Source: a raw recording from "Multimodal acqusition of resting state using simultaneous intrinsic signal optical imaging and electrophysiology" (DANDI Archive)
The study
The sensorimotor cortex of two anesthetized squirrel monkeys was recorded at rest, over 35 sessions, with intrinsic signal optical imaging and a 32-channel linear electrode array at the same time. The collection lets spontaneous blood-related fluctuations be compared with local neural activity.

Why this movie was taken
It is one session of many, not chosen for what it shows, and may be uneventful. Adult male monkey CS (15 years), no stimulus, array inserted at a somatosensory site. No dye: 630 nm reflected light mainly follows blood oxygenation and volume, and single cells are not resolved. Left: a still, contrast-stretched reference photo of surface vessels, repeated in every frame. Right: reflectance change (dR/R); mid-gray is none, darker usually means more deoxygenated hemoglobin, brighter less. Fixed contrast, -0.02% to +0.02%. Harsh black-and-white speckle is likely glare, electrode or noise. The authors' processing apparently kept only slow fluctuations. Two raw frames (2 per s) are averaged per movie frame, with 0.7 px smoothing; 160 frames, 0 to 159 s, cut from a longer recording (raw frames 1008-1327 of 1800). No motion correction was added for this clip. Scale is not recorded; the view may be rotated or mirrored. The electrical recording is not shown.

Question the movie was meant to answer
How, if at all, does reflectance vary over space and time across the resting cortex?

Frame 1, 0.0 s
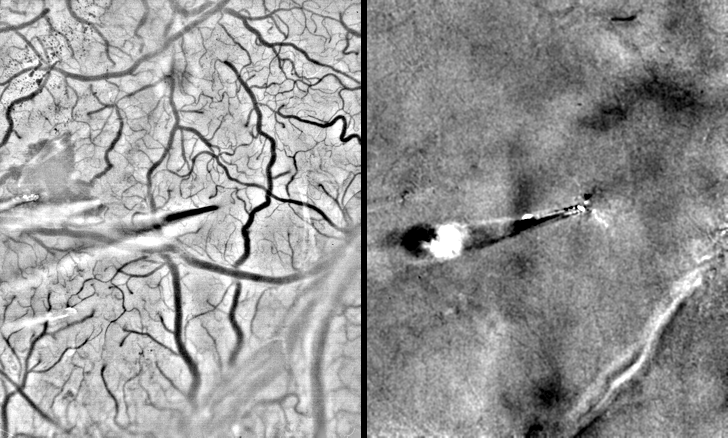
This is living somatosensory and motor cortex in an anesthetized squirrel monkey, where neurons, glia and capillaries share tissue beneath a branching net of pial arteries and veins. Neurons keep firing without a stimulus. In cortex generally, local activity raises oxygen use and, through neurons, astrocytes and vessel-wall muscle, dilates arterioles, so fresh blood washes deoxyhemoglobin out of capillaries and draining veins. Vessel tone also drifts on its own, at around 0.1 Hz and slower. At 630 nm deoxyhemoglobin absorbs strongly, so the experiment asks whether these slow blood changes are organized in space and time, and whether they track the neurons recorded by the array.

At this moment the cortex is not uniform. An elongated patch beyond the array tip and a smaller one beside the large pale vessel are darker, suggesting locally more deoxygenated or pooled blood, while much of the tissue lies near baseline with faint, broad lighter areas. The large vessel has a bright, paired-edge outline, which could reflect a change in its oxygenation or caliber, but slight movement would give similar edges. Signals along the electrode shaft are probably glare. One frame cannot show whether the dark patches are rising, fading or fixed.

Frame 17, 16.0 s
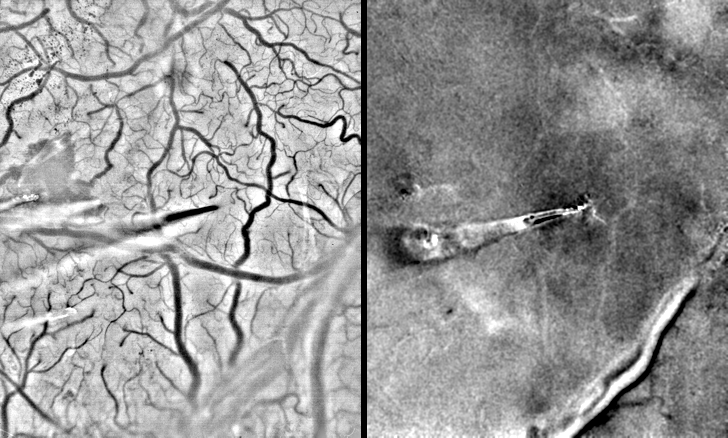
The cortex's blood signal is changing region by region, over seconds. Beyond the array tip, the dark patch condenses and deepens by 3 to 5 s, fades through 13 s, and by 16 s gives way to near-baseline and lighter tissue. Below the shaft, a patch is light by 4 to 6 s, mildly dark at 12 s and light again by 16 s. The patch beside the large vessel clears sooner, its surroundings brightening briefly around 5 to 8 s, while tissue around the array tip has darkened by 16 s. So the first patches were transient, not fixed pigment or shadow. Deoxyhemoglobin or blood volume probably rose locally, then fell as arteriolar tone changed and fresher blood arrived; without the recording, drifting vessel tone and neurally driven flow cannot be separated.

From 11 s, faint pale lines appear along two veins draining the tissue below the array. Better-oxygenated outflow could lighten them, but each is at first light on one side and darker on the other, which suggests slight movement. The large vessel's strengthened bright and dark edges could likewise be local displacement or a change in caliber.

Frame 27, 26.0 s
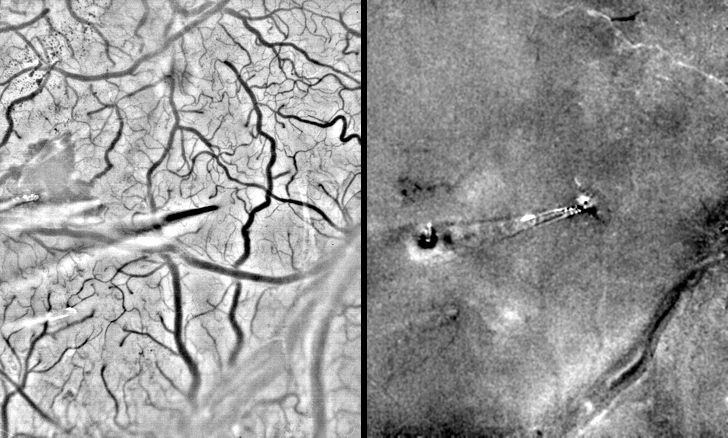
The cortex goes through a second local swing in its blood signal, then becomes nearly even. Around the array tip and toward the large vessel, tissue darkens further to about 18 to 20 s, while patches beyond the tip and below the shaft lighten. This contrast fades from 21 s, but beside the large vessel's upper end a separate dark patch builds to about 24 s and is still present at 26 s, when most other tissue is even. Deoxyhemoglobin or blood volume probably rose near the tip and then fell as inflow changed, with the upper-end territory a few seconds later.

The veins follow a different course. The one passing the tip stands out pale at 19 to 21 s mainly because the tissue beside it has darkened; the vein itself stays close to baseline, so fresher outflow is not needed to explain it. Another at the far edge does lighten in its own right, well above its flanking tissue, peaking near 22 s and staying light, while a thin vein below the shaft darkens. Fresher outflow or narrowing fits the far-edge vein better than movement. The large vessel's bright edge turning dark could be local displacement or a caliber change.

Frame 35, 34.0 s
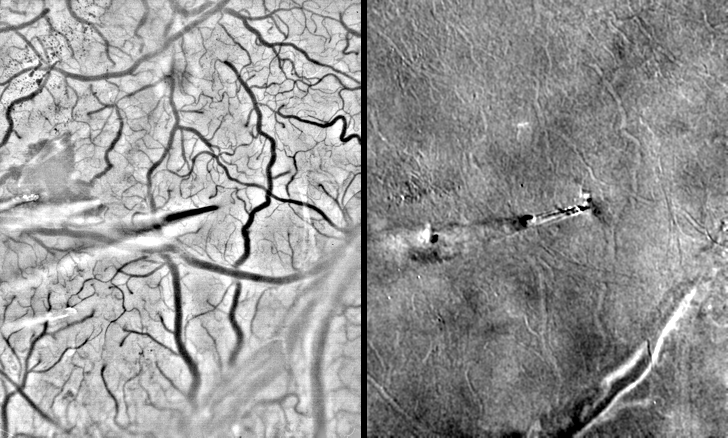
The cortex's slow blood signal reverses in places while most tissue stays near baseline. Along the large vessel's lower flank, tissue that was light at 26 to 27 s evens out by 29 to 30 s and holds a dark patch by 33 s; near the vessel's upper end, dark tissue lightens. A light spot below the shaft fades as tissue beside it darkens. Deoxyhemoglobin or blood volume is thus probably rising in one territory relative to another. That shows vessel tone or drive is not uniform, but it cannot exclude a shared rise and fall, because the field-wide average is held at zero in this clip and any common swing has been removed.

The far-edge vein loses its lightness by about 31 s, as a passing oxygenation change would. From 31 s many vessels gain fine light-and-dark edges together, so slight tissue movement, perhaps from breathing or brain-volume change, now probably dominates these lines, including the weak new one along the vein passing the tip. The large vessel's bright far edge, growing from 29 s, could be local displacement or a caliber change.

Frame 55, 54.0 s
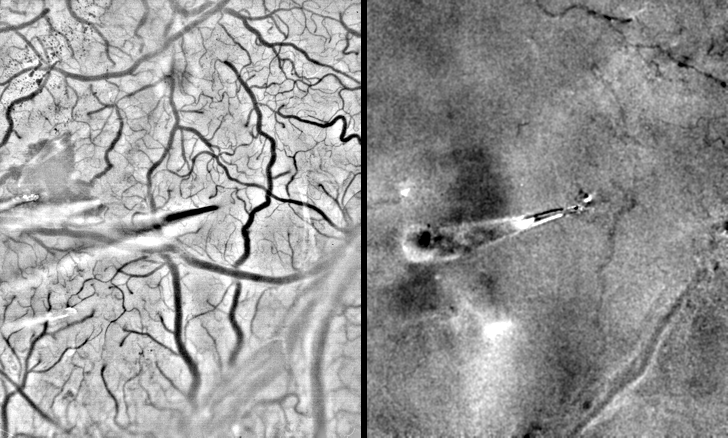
The cortex now produces its clearest local swing so far. Below the shaft, tissue darkens in two spots by 37 s, condenses into one focus by about 40 s, breaks up through 47 s, then lightens at the same place by 51 to 54 s. Deoxyhemoglobin or blood volume probably rose there, then fresher inflow overshot. Evoked activity can produce that sequence, but so can drifting arteriolar tone. As this focus brightens, tissue on either side of the shaft's outer part darkens. Reflections there are also spreading, and the dark area above the shaft ends along a straight vertical line that vessels would not draw, so shifting fluid, shadow or a camera offset probably contributes to these patches.

Some surface vessels darken later: one at the top from 47 s, the vein passing the tip by 51 s. Relief texture had gone by 37 s, so these single dark lines better fit deoxygenated or fuller vessels than movement. The large vessel's bright edge collapses by 41 s, soon after that texture, as local displacement or a caliber change could make it do.

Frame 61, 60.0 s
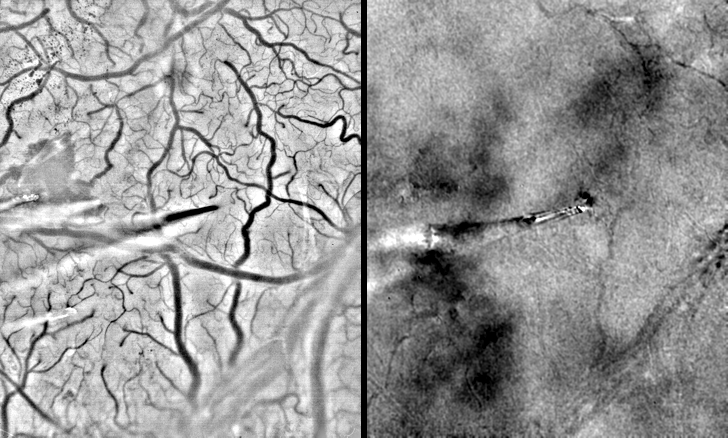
The cortex's slow blood signal reverses again below the shaft: the light focus fades by 57 to 58 s, and tissue there and beside it turns strongly dark by 60 s. Deoxyhemoglobin or blood volume is probably rising again. Dark near 40 s, light by 51 to 54 s and dark again at 60 s, this territory cycles in roughly 20 s. That is slower than the roughly 0.1 Hz often reported for arteriolar vasomotion [PMC11023696], and slow filtering alone can give irregular signals this spacing, so the interval does not favor vasomotion over recurring neural activity. The dark area's side toward the tip ends along a straight vertical line, so part of its outline may come from the camera or processing.

Beyond the tip, a second territory darkens from 57 s into a patch near the upper vessels with a band reaching toward the tip. It lies far from the shaft, so shifting reflections explain it poorly. The two territories darken together while tissue between them stays lighter, suggesting partly shared timing without uniform change. Glare along the outer shaft reorganizes at the same time, so dark tissue touching it remains less certain.

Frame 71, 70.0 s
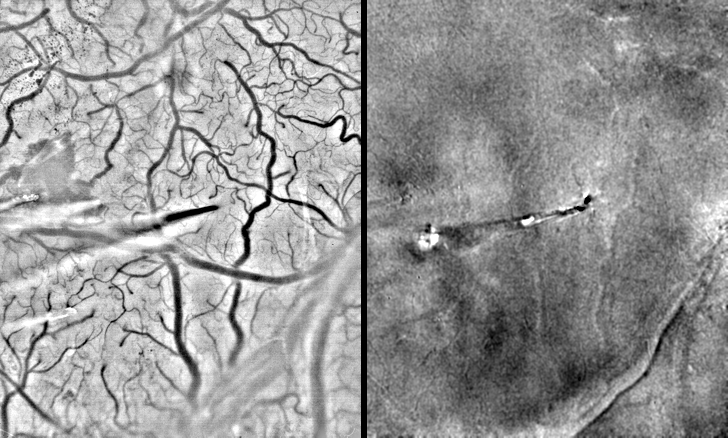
The cortex completes the dark phase of its second swing below the shaft. The focus deepens to its strongest at 62 to 63 s, shrinks by 65 s and leaves only a weak, broad dark area by 70 s. Deoxyhemoglobin or blood volume probably peaked and was then diluted by fresher inflow. The recurrence, about 22 s after the earlier peak, marks one favored site, but two cycles cannot separate slow vasomotion from recurring neural drive. No bright overshoot has followed yet. The territory beyond the tip shrinks slightly earlier, from 62 to 63 s, while tissue along the large vessel's lower flank darkens later, to about 66 to 68 s, so timing is shared only loosely.

Veins change too. The lower part of the vein passing the tip is itself dark at 62 to 63 s and fades by 67 s; its middle part stands out mainly because tissue beside it has lightened. Fine vessels below the shaft peak about 2 s after their tissue, as draining deoxygenated blood might. By 70 s the vein passing the tip is pale on one edge only, which suggests movement rather than fresher outflow. Outer-shaft glare collapses by 65 s, so changes beside it remain uncertain.

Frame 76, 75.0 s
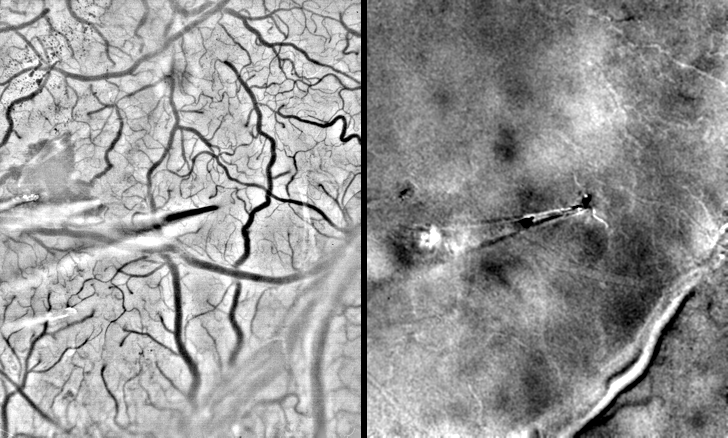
The cortex enters the light phase of its second swing below the shaft, while the dark signal breaks up and reappears elsewhere. The weak, broad dark area fragments from 72 s, and lighter tissue emerges within and beside it by 74 to 75 s, about 12 s after the 62 to 63 s peak. The first swing had a similar delay, though this lightening is patchier, and slow vasomotion or recurring neural drive could each produce it.

Tissue beyond the tip also lightens from 72 s, probably as fresher inflow dilutes deoxyhemoglobin. Meanwhile small dark foci sharpen on both sides of the shaft, and tissue between the tip and large vessel darkens steadily to 75 s. Neighbouring territories are therefore out of phase relative to the field average, as local arteriolar control would allow, although removing that average can exaggerate opposition. The focus nearest the shaft could partly be shadow.

Fine pale lines appear on many vessels by 74 to 75 s. They are single, fairly symmetric lines, and the vein draining tissue below the shaft is lighter in its own right, which fits fresher blood or narrowing better than sideways movement. The vein passing the tip is pale chiefly against darkening tissue. The large vessel's edges strengthen too, from local displacement or caliber change.

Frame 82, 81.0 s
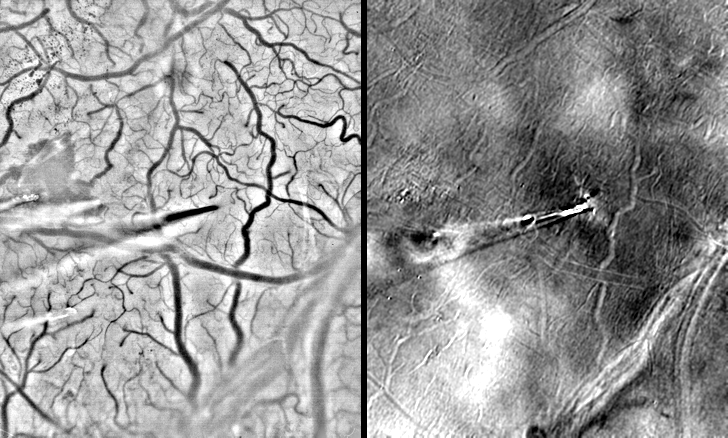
The cortex's second swing reaches a strong light phase below the shaft. Lightening spreads from 76 s, and by 79 to 81 s a focus exceeds the display range, so deoxyhemoglobin or blood volume has probably fallen sharply there. This comes about 17 s after the dark peak, compared with about 14 s in the first swing, so the delays are only roughly alike and my claim of similar delays was premature. Slow vasomotion can vary this way, as can changing neural drive.

Tissue around the tip and toward the large vessel does the opposite, darkening to about 78 to 79 s and then easing slightly near that vessel. Relative to the field average, blood content is strongly out of phase between these territories; removal of a shared swing could exaggerate that.

The vein passing the tip recovers from mildly dark at 78 s to about baseline by 81 s while its tissue stays dark, so much of its paleness is contrast with that tissue. Its line is more symmetric than a sideways shift would make it. Widespread relief texture from 77 to 78 s does indicate slight movement. The vessel crossing it, however, gains pale lines on both walls, which a simple shift would not produce; narrowing or a slight focus change fits better.

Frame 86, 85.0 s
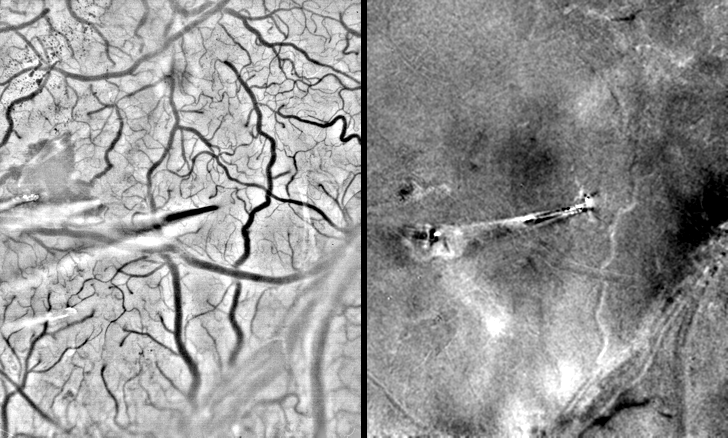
The cortex's opposed blood signals shift to new places. After little change to 82 s, the light focus below the shaft shrinks while separate light patches grow beside the large vessel's lower end by 84 to 85 s. Deoxyhemoglobin or blood volume probably recovers in the first territory as it falls in the second. This could be staggered arteriolar dilation or a spreading wave, but separate foci favor staggering.

Tissue around the tip eases toward baseline, leaving a faint dark patch above it. Beside the large vessel's upper end, by contrast, tissue darkens from 81 s and passes the display range by 85 s, at the place that was dark near 24 s. Deoxygenated blood may be accumulating there, though fluid or shadow along the vessel could add to so sharp a change.

Relief texture and the crossing vessel's paired lines fade by 85 s. The middle part of the vein passing the tip has meanwhile become lighter in its own right, above both baseline and its flanks, so better-oxygenated outflow or narrowing is now plausible there. Its lower part is only slightly lighter than the light tissue around it and still shows a darker side, so slight displacement explains that segment at least as well.

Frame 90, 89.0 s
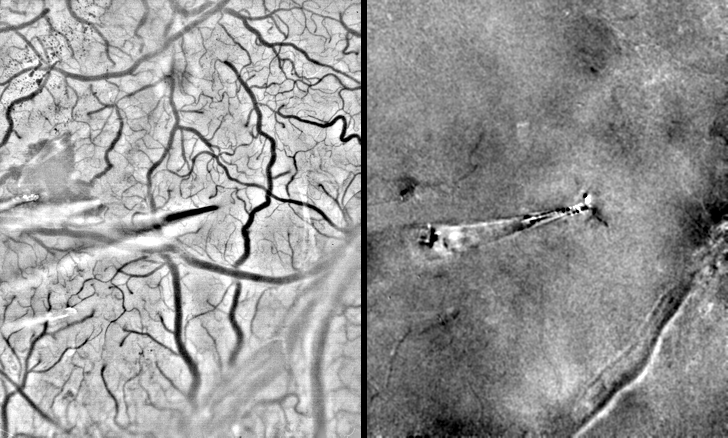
The cortex's opposed blood signals weaken at different rates. The light focus below the shaft fades steadily and is gone by 89 s, and the patches beside the large vessel's lower end dim to a faint glow. The dark area above the tip dissolves, but the one beside the large vessel's upper end shrinks only at its margins, its core staying strongly dark at 89 s. Deoxyhemoglobin or blood volume is therefore probably recovering in the light territories and being diluted more slowly in the upper-end one; whether local arteriolar tone or neural drive sets these rates is not shown. A dark patch also emerges near the upper vessels from 87 s, with mild darkening and fine dark vessels in tissue below the outer shaft.

The pale vein passing the tip blends into its surroundings from 86 s. In its middle part this happens mainly because neighbouring tissue brightens to match it; in its lower part vein and tissue fade together. The lost line therefore does not itself report a drop in venous oxygenation.

The large vessel's dark interior and bright far edge sharpen while relief texture elsewhere stays weak. Whole-tissue movement explains this less well than before; local displacement or a caliber change is more likely.

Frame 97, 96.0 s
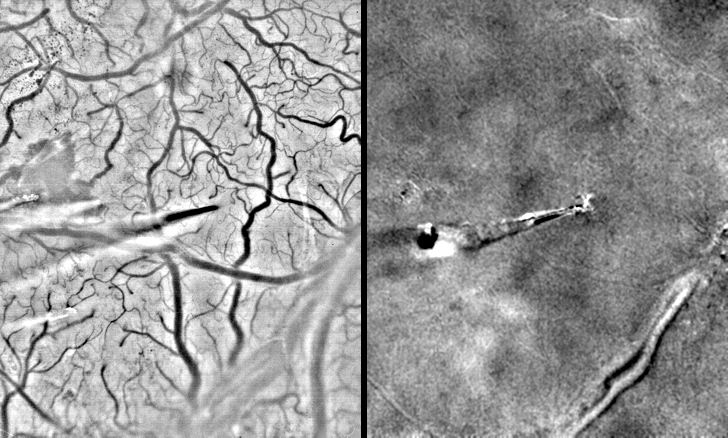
The cortex below the outer shaft turns from its dark phase to a light one. Mild darkening deepens to about 90 to 91 s, eases by 92 s, then gives way by 94 s to separate light patches that strengthen through 96 s. Deoxyhemoglobin or blood volume has probably fallen there as fresher inflow arrives. Fine vessels in this tissue stay dark to 92 s and nearly vanish by 94 s, so they clear with the tissue, as draining microvessels would. This light phase follows the 79 to 81 s peak by about 15 s, again an irregular rhythm. Glare is growing beside the shaft, but the patches extend well away from it.

Neighbouring territories again move oppositely: tissue toward the large vessel loses its lightness and darkens by 94 to 95 s, while the dark patches near the upper vessels and beside the large vessel's upper end fade.

The large vessel's dark interior fades by 92 s and becomes pale between dark edges by 95 to 96 s. That reversal could be a caliber or oxygenation change, but fine pale lines reappear elsewhere, so movement remains possible.

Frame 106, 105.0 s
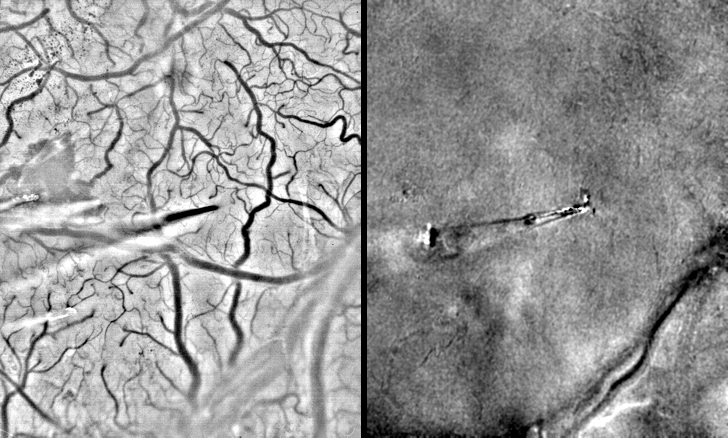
The cortex below the outer shaft finishes its light phase and turns dark again. Its lightness broadens and peaks at 98 to 99 s, fades by 102 s, and by 104 to 105 s dark tissue with fine dark vessels replaces it, so deoxyhemoglobin or blood volume has probably risen again. This dark phase comes about 15 s after the last, fitting irregular vasomotion, though recurring neural drive is equally possible. The fine vessels darken with the tissue, as draining microvessels would.

Tissue around the tip does the reverse, darkening at 98 to 100 s, then recovering, while light patches remain nearer the tip and along the large vessel. However, an unnaturally straight border divides light from dark above the shaft at 98 to 100 s, so a camera offset may exaggerate this opposition.

The large vessel's pale interior turns dark from 102 s as relief texture fades. Returning deoxygenated or fuller blood could explain that, but this pale-to-dark switch coincides with the change in texture, so movement remains possible.

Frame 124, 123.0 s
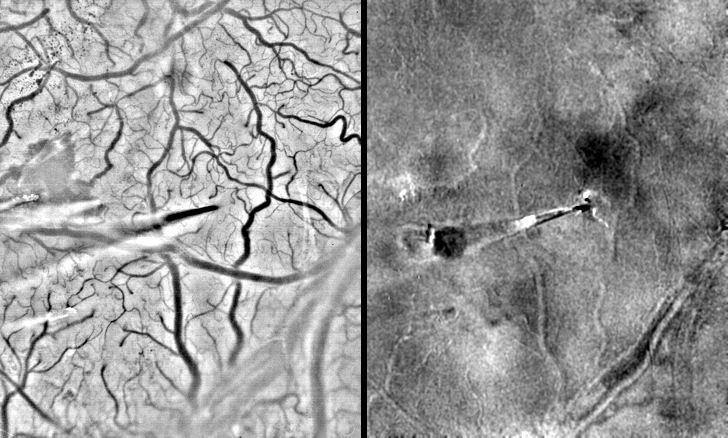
The cortex below the shaft holds its dark phase longer than before, then clears as another territory darkens. A small focus visible at 108 s softens into a weaker band by 111 to 114 s, condenses at the same place to a strong peak at 117 s, shrinks by 120 s and largely clears by 123 s, with light tissue beside it. Deoxyhemoglobin or blood volume probably rose twice there without a clear light phase between, so the roughly 15 s spacing I noted does not hold. A recurring fixed focus suggests one arteriole's territory or a local neural source, though the dark streak joining it to the shaft could be a draining vessel or shadow.

Beyond the tip, tissue near the upper vessels lightens at 114 to 117 s, then fades. Nearer the tip, a strong dark patch emerges between 120 and 123 s, so the territories remain staggered.

By 123 s pale lines mark many vessels at once, and the large vessel's edges rearrange; movement is more likely than simultaneous venous oxygenation.

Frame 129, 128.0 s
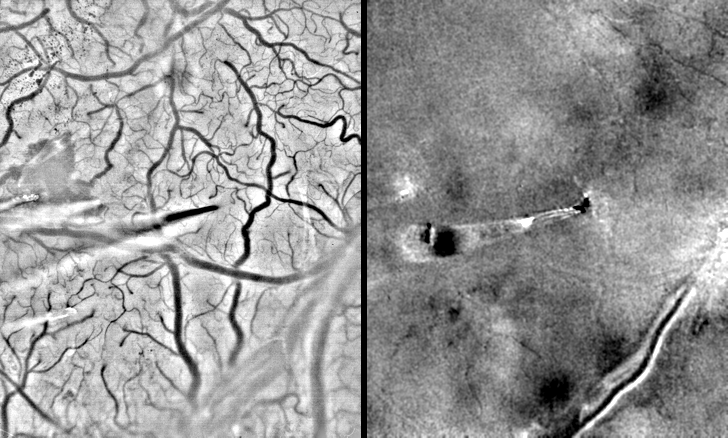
The cortex hands its dark signal from one territory to others. The strong patch above the tip fades in place from 124 s and is nearly gone by 128 s, while a weaker patch farther out, already faint at 123 s, sharpens by 125 to 126 s and persists. Since each changes in place, staggered arteriolar tone fits better than a travelling wave, though neural drive could be staggered too. Below the shaft, the former dark focus is now weakly light, peaking near 125 s.

Two foci beside the large vessel's lower end darken from 124 s and are strong by 127 s. They lie near the ends of two draining veins but are broader than those veins, so deoxyhemoglobin or blood volume is probably rising in tissue rather than only in outflow. Tissue at the vessel's upper end lightens oppositely, the lightness spreading toward the tip.

The pale vein lines fade by 127 to 128 s as the large vessel's dark-and-bright far edge sharpens. That edge has so far followed its own time course rather than the whole tissue's slight shifts, so local displacement or a caliber change remains more likely there.

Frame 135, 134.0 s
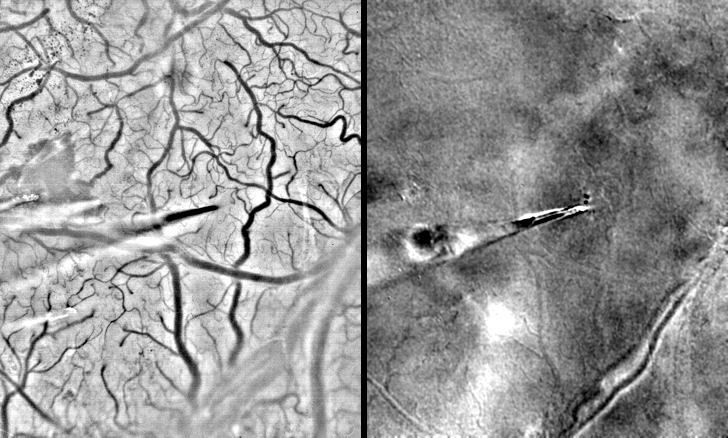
The cortex below the shaft enters a strong light phase while its dark territories near the large vessel clear. The weak lightness left from about 125 s condenses into a focus by 130 to 131 s, then brightens and widens past the display range by 134 s, with a second patch growing beyond it. Deoxyhemoglobin or blood volume has probably fallen sharply there, at least 17 s after the dark peak at 117 s but in two steps, the first about 8 s after it. Slow vasomotion or recurring neural drive could each give so uneven a rhythm.

Meanwhile the two dark foci beside the large vessel fade in place from 129 s and are nearly gone by 133 s. Tissue between that vessel and the tip loses its lightness by 131 s, then darkens patchily, so territories remain out of phase. Darkening along the shaft has a straight border and is probably partly shadow or an imaging offset.

Lines return along draining veins from 131 s, light on one side and dark on the other, as slight sideways movement would make them. The large vessel's edge weakens over the same seconds, so it does not simply track that movement.

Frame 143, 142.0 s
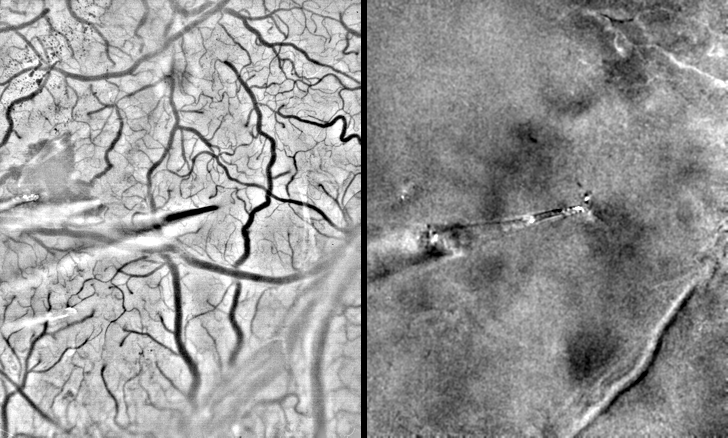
The cortex below the shaft ends its light phase as its diffuse dark areas break into separate foci. The light focus shrinks steadily from 137 s and is gone by 141 s, so deoxyhemoglobin or blood volume has probably returned toward baseline there. Near the large vessel's lower end, diffuse darkness that first lies over the smaller of the two foci seen near 127 s condenses by 141 to 142 s into a strong focus a little farther along. It settles between those two earlier sites, where tissue was only mildly dark before, so this is a neighbouring patch rather than a clean return to one spot. Adjoining arteriolar territories, a shifting neural source or pooling near the end of a draining vein could each explain it.

Around the tip, broad darkness clears, leaving patches above the shaft and just beyond the tip; another sharpens near the upper vessels from 138 s. Local vessel tone or neural drive could produce this mosaic.

A branching upper vessel beside that last patch turns pale from 138 to 139 s and brightens through 142 s, well above its flanking tissue, even as lines on the draining veins fade. Better-oxygenated blood or narrowing therefore explains it better than whole-tissue movement.

